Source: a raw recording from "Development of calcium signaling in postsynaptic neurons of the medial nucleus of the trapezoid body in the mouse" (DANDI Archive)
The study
The authors image calcium in neurons of the medial nucleus of the trapezoid body (MNTB), an auditory brainstem relay, in slices from mice aged one day to three weeks (hearing starts at about day 12), while giving transmitter receptor agonists or trains of electrical stimuli.

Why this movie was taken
It is one of many recordings covering ages and agonists, not chosen for what it shows. The slice is from a female mouse at postnatal day 13; DHPG, an agonist of group I metabotropic glutamate receptors, was applied, but when and at what dose is not stored. Left: widefield GCaMP fluorescence (brighter when calcium rises), not corrected for bleaching. Right: dF/F against the first 40 s, roughly corrected for bleaching; dark grey is no change, black -1.7%, white +5.2%, so small changes fill the range. Paired light and dark edges there suggest tissue movement, slowly darkening cells may be bleaching, and horizontal bands or uniform shifts may be optical. Motion is not corrected. It runs 0 to 594.8 s in 100 frames (every second raw frame, about 6 s apart), pixels binned 4x4. Spatial scale not recorded.

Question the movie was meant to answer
Does calcium in MNTB neurons of this age change when DHPG is applied, and if so in which cells and when?

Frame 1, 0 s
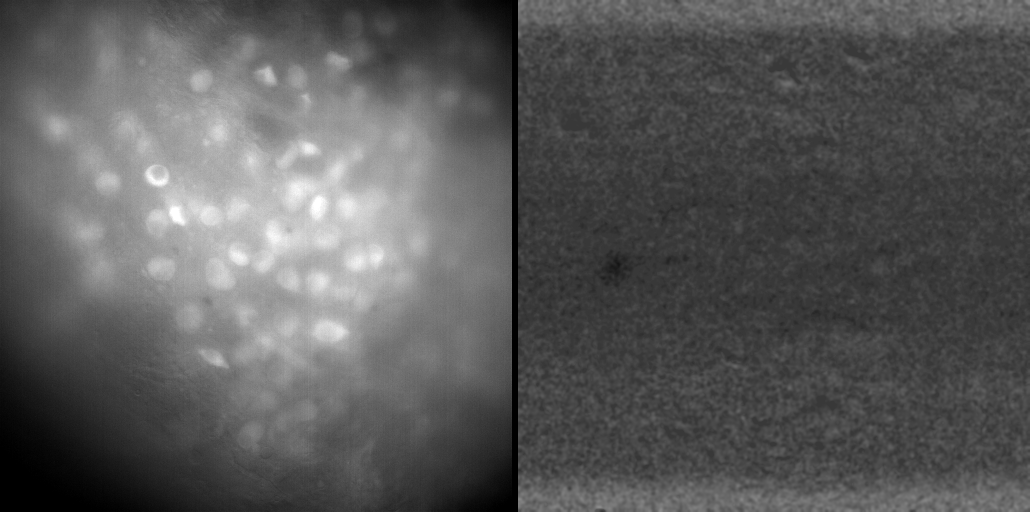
The tissue is the MNTB, where each round principal neuron normally receives one giant glutamatergic terminal, the calyx of Held, and converts its well-timed spikes into glycinergic inhibition of other auditory nuclei. At P13, about a day after hearing begins, fast AMPA receptors carry most of that relay. DHPG tests a slower route: group I metabotropic receptors (mGluR1/5) couple through Gq and phospholipase C to IP3, which releases calcium from the endoplasmic reticulum, and they can also open cation channels in the membrane. How strongly neurons of this age still use that route is the question.

Dozens of GCaMP-expressing somata lie clustered at different depths. One forms a ring around a dim centre, as expected when the indicator stays out of the nucleus. A few bright, angular cells may be damaged neurons with high resting calcium, but raw brightness also depends on expression and focus.

The population appears to be at rest, with no group of cells standing above baseline in dF/F. One blurred soma at the lateral edge of the cluster sits below its own 40 s average, so its calcium probably rises within the baseline period, suggesting spontaneous activity; a local focus change could do the same. The broad horizontal bands cross cell boundaries and are probably optical.

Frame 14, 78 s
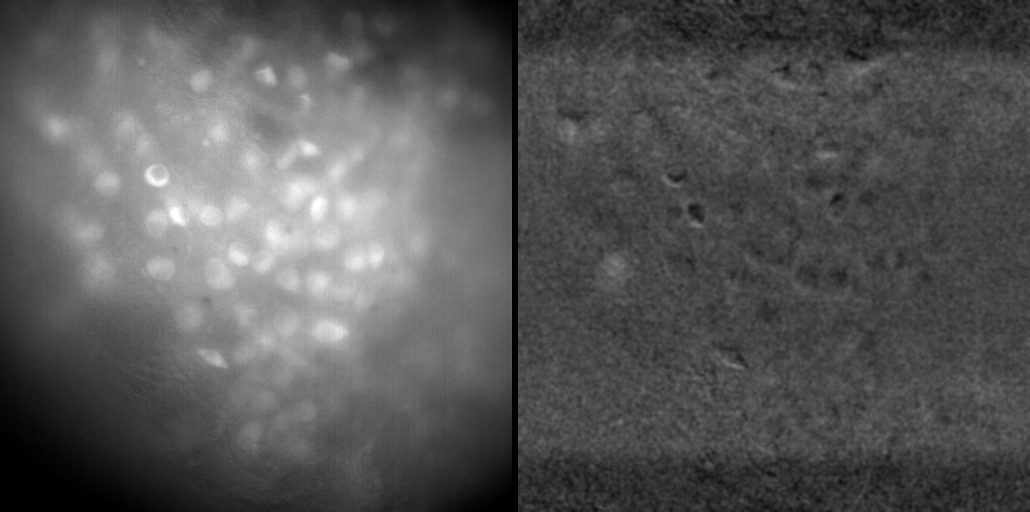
The MNTB population still shows no shared calcium rise, so there is no sign yet of principal neurons responding together through mGluR1/5. Only the central neurons support this throughout, because from 24 to 66 s dark bands cover the upper and lower tissue, somata and cell-free neuropil alike, and hide the marginal neurons for optical rather than neuronal reasons. The exception is the blurred soma at the edge of the cluster. It climbs steadily from below its baseline mean at 0 s to roughly 1% above its surroundings by 66-78 s, without falling back.

Such a slow ramp does not look like a spike burst, whose calcium would normally rise and clear within seconds. The cell may be gradually accumulating calcium through leak, slow store release or failing extrusion, but an out-of-focus soma drifting toward focus would look the same. Because the rise began within the first 40 s, it cannot be assigned to DHPG.

The ring-shaped cell, its bright angular neighbour and the spindle-shaped cell develop paired light and dark edges, so the slice is probably shifting slightly. Several central somata darken faintly, more likely from bleaching or this shift than from falling calcium.

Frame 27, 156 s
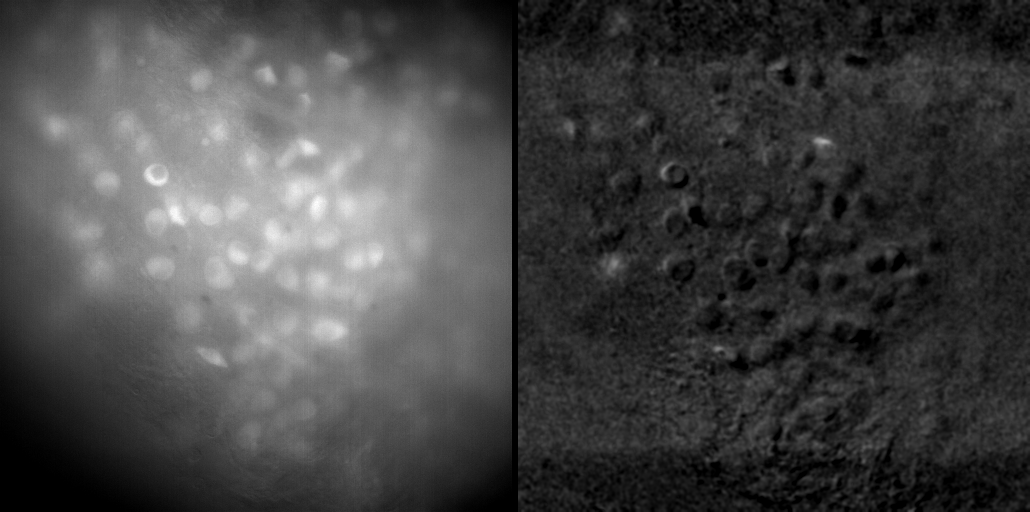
The MNTB principal neurons still show no shared calcium rise; from 120 to about 144 s the slice itself moves. Somata across the cluster, with the texture between them, gain light edges on one side and dark edges on the other, all pointing roughly the same way. Neurons responding through mGluR1/5 would instead brighten across the soma. A swelling or settling slice, or a change in bath flow, could cause this shift. A solution switch is possible, but it does not date DHPG's arrival.

Many somata also end slightly darker than the neuropil around them, probably from bleaching and lost focus, though a small fall in resting calcium cannot be excluded. The whole field darkens by 150-156 s, and dark bands hide the marginal neurons at 96, 114, 132 and 144 s; both cross cells and neuropil and are probably optical.

The blurred edge soma pauses near 0.9% above its surroundings until 114 s, then climbs again to about 1.7% by 144 s. This second climb coincides with the slice movement, and the bright spot becomes more compact at the same time. That favours focus drift over gradual calcium loading, without settling it.

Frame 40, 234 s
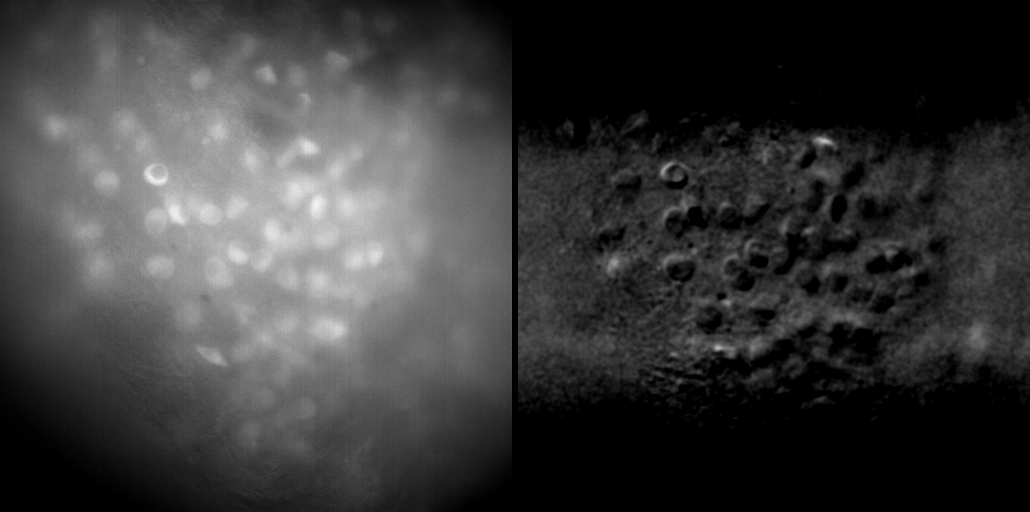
The MNTB principal neurons still show no shared calcium rise, so mGluR1/5 signalling has produced no detectable population response by 234 s. The slice moves again instead: the paired edges around somata soften or turn near 168 s, then return stronger by 180 s and persist. Fine fibre-like texture below the cluster gains the same relief, so the tissue is shifting as a whole, probably through settling, swelling or changing bath flow.

Many somata continue to darken relative to the neuropil, most likely because bright, focused cells bleach and blur more than their surroundings. A fall in resting calcium remains possible, but these signals cannot show it.

Three blurred spots now stand above their surroundings. The edge soma keeps its excess with little further gain. A spot at the upper margin, faint at 156 s, reaches about 1.5% by 216 s. On the flank opposite the edge soma, another emerges abruptly around 186-204 s, levels off near 1.2% and persists. These may be deep cells slowly loading calcium, but two of them appear or grow while the slice is shifting, so drift toward focus is at least as likely; they are weak evidence for DHPG. The deep dark bands at 162 and 234 s cut across cells and are probably optical.

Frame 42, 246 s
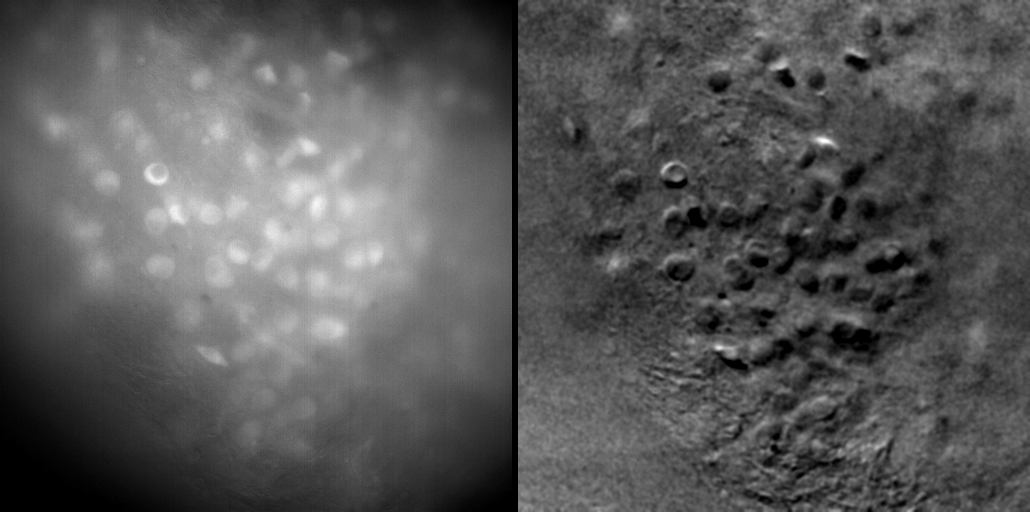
The MNTB principal neurons still show no calcium response to mGluR1/5 activation. The field returns to near its baseline level between 234 and 240 s, but cell-free neuropil recovers along with the somata. The bands therefore lift from the whole tissue, which points to optics rather than a calcium wave.

Somata near the upper border, hidden at 234 s, can be read again. Like the central neurons, several are darker than the surrounding neuropil, and some carry a light edge on one side. The fibre-like tissue below the cluster has similar relief, so displacement extends well beyond the central neurons. Bleaching and lost focus remain the likeliest causes of the dark somata, without excluding a small fall in resting calcium.

The two blurred spots on opposite flanks keep their modest excess through the recovery, so they are local features rather than part of the bands. Neither rises further, and slow calcium loading and focus drift remain equally hard to separate.

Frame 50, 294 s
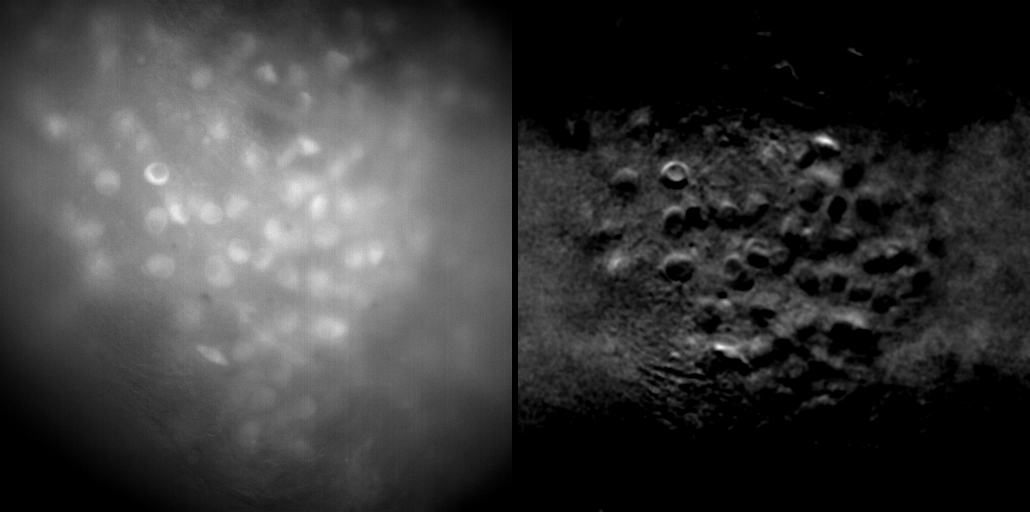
The MNTB principal neurons still show no calcium rise attributable to mGluR1/5: through 294 s no soma newly brightens as a whole, and no group of somata rises above its neuropil. The clearest tissue change comes between 270 and 282 s, when the slice shifts again. One-sided light edges sharpen on somata, on the fibres below the cluster and on the spindle-shaped cell. The somata also darken, but the neuropil dims with them, by about 0.8% between 270 and 276 s, so most of this is a field-wide loss of signal and not a sudden fall in somatic calcium. Bleaching and lost focus probably add the slower darkening of somata relative to neuropil.

At 294 s the signal drops across the upper and lower parts of the field within one sampling interval, taking cell-free tissue with it. It is therefore probably optical, and any small responses in those somata would be hidden.

The blurred edge soma keeps its local excess through both changes without a clear new rise, so it offers no evidence of DHPG-triggered store release. The spot on the opposite flank fades from about 1.2% to 0.8% above its surroundings, as a cell leaving focus or slowly clearing calcium would.

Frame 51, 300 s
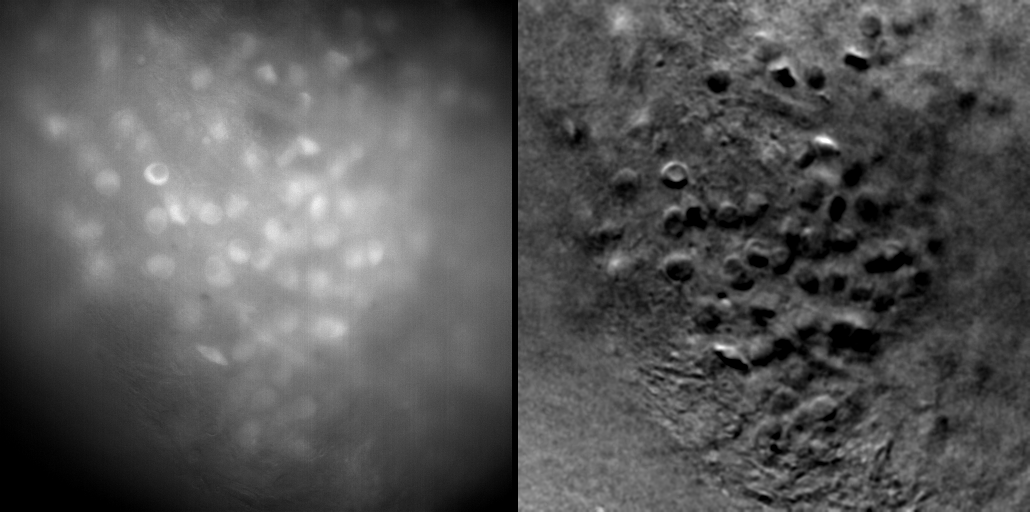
The MNTB principal neurons show no mGluR1/5-driven calcium rise between 294 and 300 s. The upper and lower tissue returns to near baseline within one sampling interval, and cell-free neuropil recovers along with the somata, so the lifting of the bands is again probably optical rather than synchronous calcium entry or store release.

The recovery lets the hidden neurons be read. Somata near the upper border are darker than their surroundings, several with a light edge on one side, and the deeper cells and fibres at the lower end carry similar relief. None is bright across its whole cell body, so no sustained response was concealed there, although a brief one could have been missed. Displacement, lost focus and bleaching still explain these patterns best.

The central somata barely change, so the earlier slice shift persists without a clear new step. The blurred edge soma also keeps its small excess, with no new rise to suggest IP3-driven release.

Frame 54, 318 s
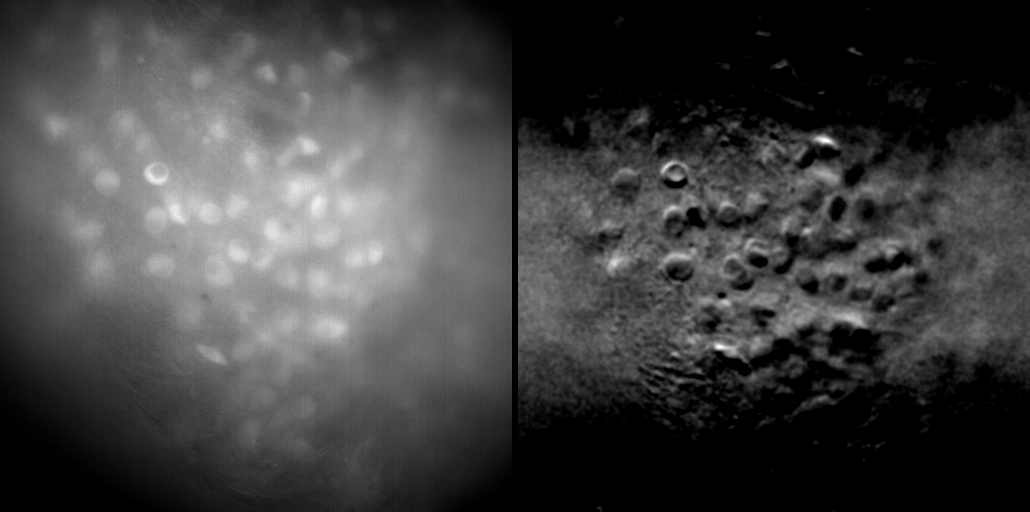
The MNTB principal neurons show no calcium rise that can be assigned to mGluR1/5 between 300 and 318 s. Through 312 s the somata and the fibres below them hold nearly the same pattern of dark bodies and one-sided light edges, so the slice stays in its displaced position without a clear new step.

At 318 s the signal again falls across the upper and lower tissue within one sampling interval, taking cell-free neuropil with it. A band with this layout also appeared at 294 s, and its return favours an optical cause over calcium signalling, which should follow cells or their connections.

The middle of the nucleus brightens by about 0.7% between 300 and 318 s, and the flanking neuropil brightens as much. No soma stands out from it, so it is not a response of particular neurons. A small change in light could do this, but so could a broad calcium rise, because widefield imaging mixes scattered light from out-of-focus cells and processes into the neuropil.

The blurred edge soma keeps its small excess without a new rise. Somata under the dark bands cannot be judged at 318 s.

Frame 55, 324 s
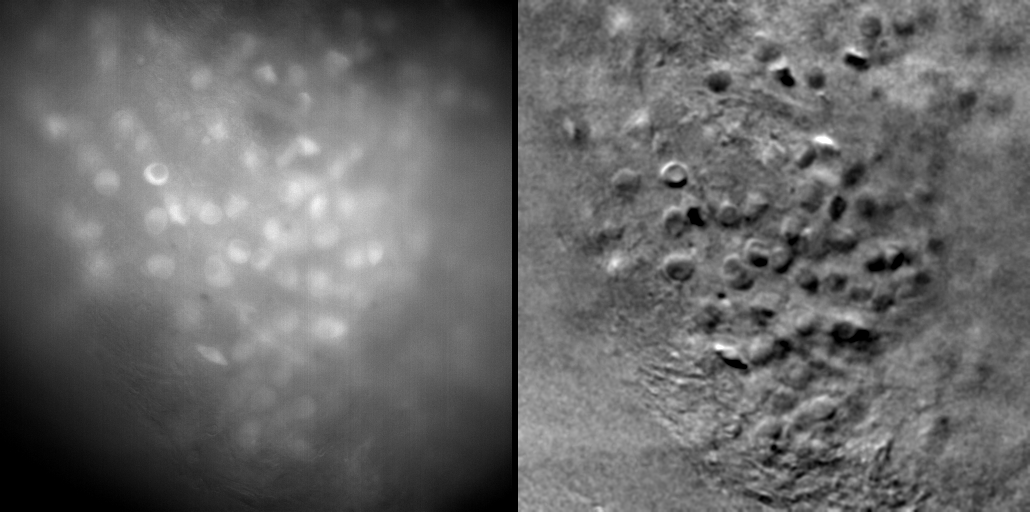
The MNTB principal neurons show no calcium rise that can be assigned to mGluR1/5 at 324 s. Tissue hidden at 318 s returns above its earlier level within one sampling interval, somata and cell-free neuropil alike, so the band again behaves like changing light rather than store release.

The brightening of the middle does not go with it. The middle and its flanks gain a further 0.4-0.5% between 318 and 324 s, so this change outlasts the band and is probably a separate process. It is shared by somata and neuropil, which fits a drift in light or a diffuse calcium signal equally well.

The uncovered neurons show no response standing above their surroundings. Those near the upper border are mostly darker than the neuropil, and those at the lower end are near the neuropil level with light and dark rims, like the fibres beside them. Displacement and bleaching remain the likeliest causes, though a response confined to the hidden moment could have been missed.

The central somata keep their relief, so the slice has moved little. The blurred edge soma keeps its small excess. Weak or absent coupling to IP3-driven release at P13 could explain the quiet somata, but DHPG may not yet have arrived.

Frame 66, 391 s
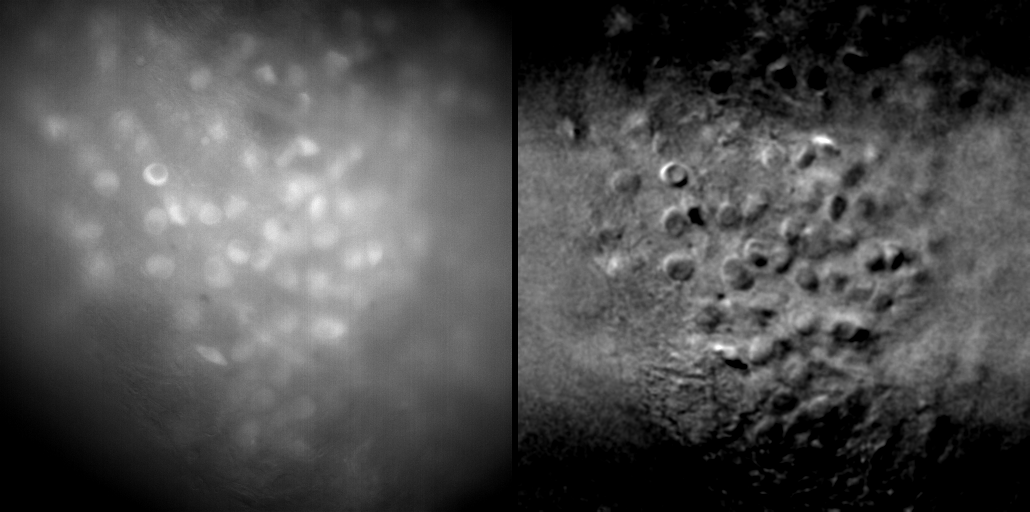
Most MNTB principal neurons still show no calcium rise of their own, but two slow changes now appear. The whole field brightens from 324 s to a peak near 373 s, reaching about 2% above its level at 300 s, then begins to fall. Somata and neuropil rise together, and cell-sparse margins rise about as much as the nucleus. That uniformity favours a drift in light or collection, but does not exclude a diffuse response: in a P7 DHPG recording of this dataset, somata and neuropil also brighten together, by about 10%.

The second change is local. A small cell on the flank opposite the blurred edge soma, toward the upper border, starts to brighten at about 340 s, climbs most between 360 and 372 s, and stands about 1% above its surroundings by 372-391 s. It brightens as one compact body with no matching dark edge, unlike shifted cells. A slow Gq-driven calcium rise would look like this; a focus change in this one cell is possible. It is the best candidate for a DHPG response so far, but a single cell without a known drug time cannot establish one.

The slice slides partly back between 324 and 342 s, softening the relief, then stays put while the small cell rises. Bands darken the margins mildly at 336 s and deeply at 373 and 391 s, probably for optical reasons. The edge soma keeps its excess.

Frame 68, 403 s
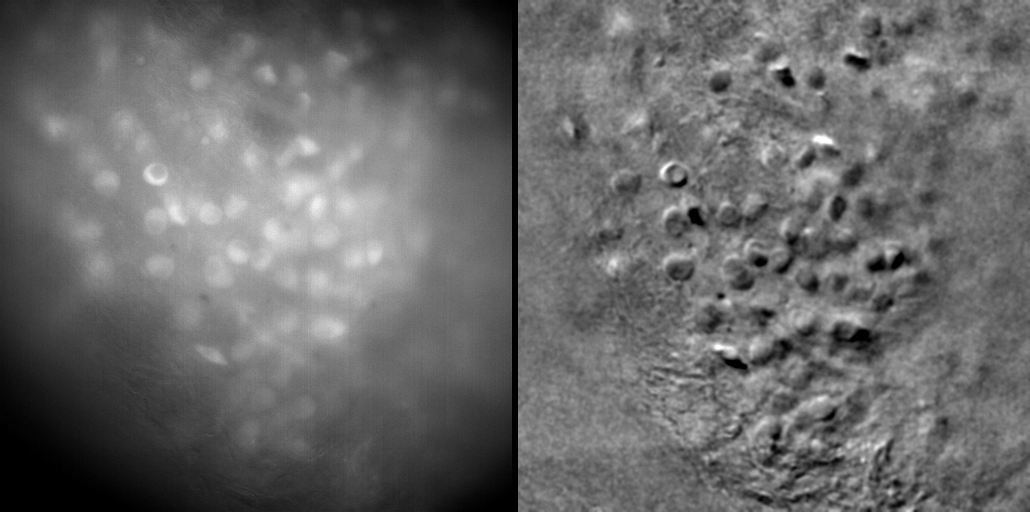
Most MNTB principal neurons show no calcium rise of their own between 391 and 403 s. The exception is the small cell on the flank opposite the blurred edge soma, which stays about 1% above its surroundings. Holding this level for about 30 s fits slow store release or sustained cation entry better than a burst of spikes, though a cell resting nearer to focus would also hold it.

The upper and lower tissue recovers partly by 397 s and almost fully by 403 s, while the middle of the cluster and its neuropil dim slightly at 397 s and then recover. Somata and cell-free tissue change together, and the middle briefly moves opposite to the borders, so light reaching or leaving the slice probably varied.

The uncovered neurons show no sustained response. Those near the upper border are again mostly darker than the neuropil, and those at the lower end carry light and dark rims like the fibres around them, which suggests displacement rather than calcium filling the soma. The central somata and spindle-shaped cell keep their relief, so the slice has not clearly shifted again. The blurred edge soma holds its excess. A response confined to the hidden moment could have been missed.

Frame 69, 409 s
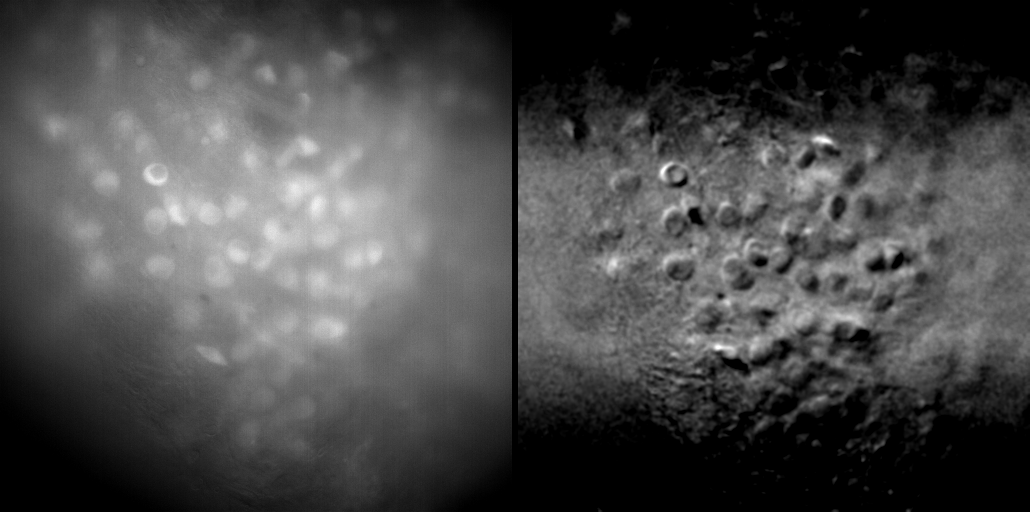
Most MNTB principal neurons show no calcium rise of their own between 403 and 409 s. Central somata keep the same dark bodies and one-sided light rims, and the spindle-shaped cell keeps its paired edges, so the slice has not clearly moved again. The small cell on the flank opposite the blurred edge soma still stands about 1% above its surroundings, so its candidate calcium rise has not yet cleared.

The signal falls deeply across the upper and lower tissue within one sampling interval, in somata, fibres and cell-free neuropil alike, while the middle and its flanks stay at the same level. Fibres at the margin of the lower band dim but keep their relief, as expected if the light changed over unchanged tissue. This layout has now recurred several times, which again favours an optical cause over calcium leaving cells.

The blurred edge soma keeps its excess without a new rise, so it gives no sign of IP3-driven release. Neurons under the bands cannot be judged at this moment. Weak coupling at P13 in most cells and DHPG not yet having arrived both remain possible.

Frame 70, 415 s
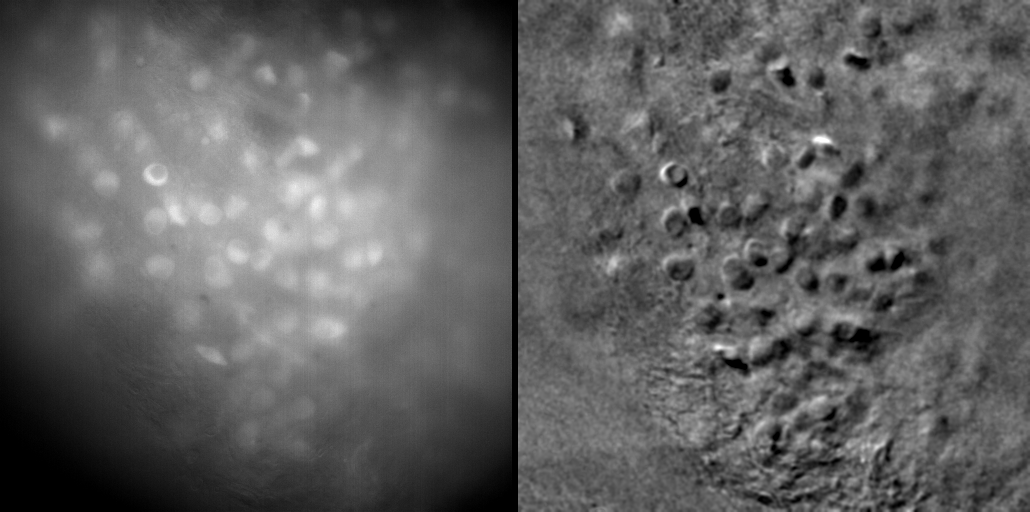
Most MNTB principal neurons show no calcium rise of their own between 409 and 415 s. The upper and lower tissue returns to near baseline within one sampling interval, in somata, fibres and cell-free neuropil together, as expected if the light varied over unchanged tissue. The middle and its flanks dim by about 0.5% in the same interval, again in somata and neuropil alike, so this is not calcium falling in particular cells.

The uncovered neurons carry no sustained response. Somata near the upper border are mostly darker than the neuropil, some with one light edge, and those at the lower end have paired rims like the fibres around them, so displacement and bleaching remain the likeliest causes. A brief response under the bands could have been missed.

The small cell on the flank opposite the blurred edge soma eases slightly, to about 0.9% above its surroundings. The central somata and spindle-shaped cell keep their relief, so the slice has moved little. The blurred edge soma holds its excess without a new rise, giving no sign of IP3-driven release.

